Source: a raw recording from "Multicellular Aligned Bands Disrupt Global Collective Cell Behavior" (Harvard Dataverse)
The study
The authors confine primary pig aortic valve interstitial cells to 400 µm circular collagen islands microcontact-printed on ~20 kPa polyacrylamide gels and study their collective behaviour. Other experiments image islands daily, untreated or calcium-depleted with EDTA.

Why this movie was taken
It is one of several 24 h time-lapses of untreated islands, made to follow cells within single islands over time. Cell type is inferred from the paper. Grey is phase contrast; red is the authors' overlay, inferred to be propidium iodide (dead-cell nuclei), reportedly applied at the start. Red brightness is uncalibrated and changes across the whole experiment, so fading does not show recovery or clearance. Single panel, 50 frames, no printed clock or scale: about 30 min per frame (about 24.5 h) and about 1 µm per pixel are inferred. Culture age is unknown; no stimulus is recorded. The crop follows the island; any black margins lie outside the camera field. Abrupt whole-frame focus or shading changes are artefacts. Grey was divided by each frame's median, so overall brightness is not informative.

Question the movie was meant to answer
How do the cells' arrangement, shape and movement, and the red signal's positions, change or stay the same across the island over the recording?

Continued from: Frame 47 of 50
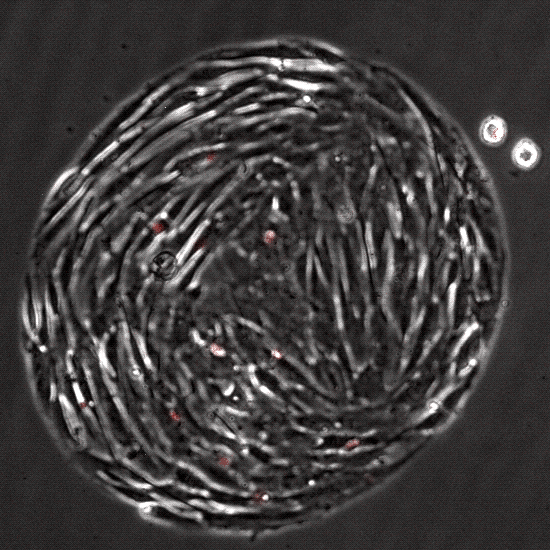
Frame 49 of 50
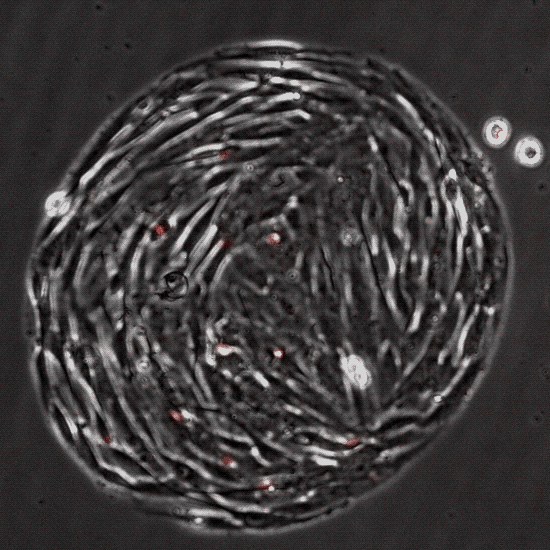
Cells at both edge and interior enter division again over this hour, while the lower-left rim slides counterclockwise. Two large round cells appear in the interior within half an hour. The one near the straight domain's lower end then becomes a lengthwise doublet, strongly suggesting mitosis; the upper-central one gives way to small bright lobes and slender bodies, probably respreading daughters, although cleavage was not caught. A bulging upper-left rim spindle also rounds up, probably entering mitosis, and a right-flank spindle swells into a thick, bright body.

One lower-left labelled nucleus moves about 40 µm counterclockwise in two steps, and the tip of a loose outer strand travels the same way along the lower rim. One inner nucleus moves about 25 µm and the others under 15 µm, so this remains local streaming, with retraction also possible for the strand.

Thin cells now cross parts of the low-contrast central patch, favouring flat cells over a gap. Strands near the doublet converge more sharply, perhaps because differently aligned domains meet there. Arcs persist, with no clear new label.

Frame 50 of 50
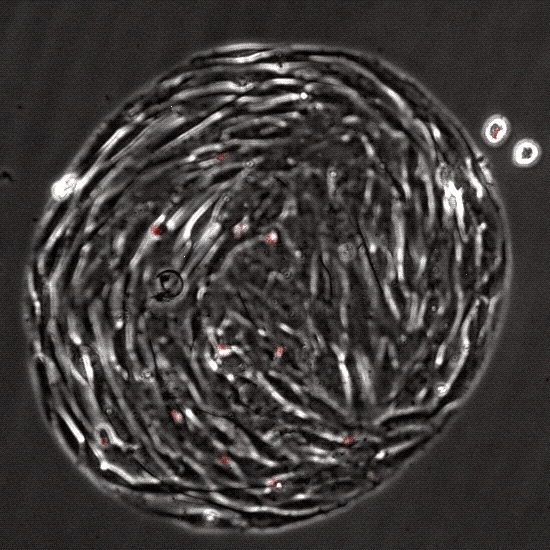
The daughters of the interior division finish reattaching within this half-hour. The doublet gives way to slender, parallel bodies on the same axis, confirming the mitosis and again fitting alignment passed on through neighbours. The round upper-left rim cell becomes a lobed body drawn out along the edge and shifts about 20 µm clockwise; cytokinesis is likely, but two daughters are not clearly separate. The swollen right-flank cell becomes a blebbing, lobed cluster, either late cytokinesis or early death. One inner labelled nucleus moves about 20 µm along the axis of adjacent spindles and now sits in a granular body, while most others shift under 10 µm, so transport remains local.

Over the day, cells keep dividing in uneven bursts, shuttle along aligned tracks, and open and close a notch in the rim, yet the arcs and differently aligned interior endure. Order therefore survives exchange of neighbours, probably through edge guidance and contact. Dead nuclei stay scattered, with no clear new label, though dye given only initially could miss later deaths. Sustained whole-island rotation is never supported.

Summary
Valve interstitial cells probably hold the island together by gripping collagen and one another while pulling with actomyosin. The collagen edge and neighbour contact probably guide their alignment; confined 3T3 fibroblasts also align around the rim of circular patterns (PMC8478414). From the start, spindle-shaped cells form arcs along most of the rim around differently aligned interior domains.

Cells repeatedly round up, become doublets and respread, fitting division. Rounding increases by about 6.5 h and peaks around 7.5–9 h; further, mostly smaller bouts follow throughout. Many daughters elongate along the local alignment within an hour.

Cells also shuttle along the arcs, usually by 20–40 µm in an hour or two where they move at all. Dead nuclei at parts of the rim move clockwise at about 13.5–15 h, and some left-side nuclei go counterclockwise by 17–19.5 h.

From about 18.5 h an outer strand at the left rim slides counterclockwise behind a small step. At 21.5–22 h the step widens into a notch roughly 30 µm deep; by 23 h, elongated cells line the border again. At 24.5 h the arcs and interior domains remain, although cells have divided and rearranged within them.

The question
The movie answers partly. Arrangement is clear: rim arcs and the straight interior domain persist from frame 1 to 50, while domain boundaries rearrange and the left rim parts and closes again (frames 38–47). Shape changes are also clear: cells cycle between spindle, round and doublet forms (frames 8, 14–19, 32, 49–50).

Movement is only sampled, because dead nuclei report passive carriage and living cells were not tracked. Their local, reversing shifts (frames 8–14, 28–40) do not support sustained whole-island rotation. Distances use the stated scale, on which the island is nearly 500 µm across; a true 400 µm island would make them about a fifth smaller. About a dozen labelled sites stay scattered, with no clear new one, but the signal is undetectable around frames 21–25, as it is in the other movies of the experiment. Later deaths, clearance and tension remain unresolved.

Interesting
1. Division preserves alignment. Several doublets lie along the local axis (frames 13, 18, 22, 32, 49), and the daughters of a crosswise division probably realigned (frames 16–17). Neighbours may correct the daughters' orientation. Alternatively the mother supplies it: in other cells, retraction fibres left during rounding guide daughters back along her footprint (PMC7614879). Confidence is moderate, since few daughters were followed. Nuclear, membrane and retraction-fibre imaging could track division angles, with N-cadherin blocked or the edge shape changed.

2. Divisions come in bouts. The peak at 7.5–9 h could reflect partly synchronised cell cycles, a response to fresh medium or handling, or chance. In sampled frames of a second island from the experiment, rounded cells become more common by about 5.5 h and stay common later, with no matching sharp peak, so a simple shared cue is not clearly supported. Image contrast rises over the same hours, which blurs such counts. Confidence is moderate for the peak, low for its cause. FUCCI reporters across many islands, with varied medium-change times, would separate these.

3. Dead nuclei stay in the layer. After the signal gap most sites reappear within about 15 µm of earlier ones and persist to 24.5 h, so neighbours may carry corpses without promptly expelling or engulfing them. Confidence is moderate for persistence, low for the mechanism, because the signal gap breaks tracking. Continuous death dye, confocal depth imaging and phagocytosis markers would show where the corpses lie and whether they are engulfed.

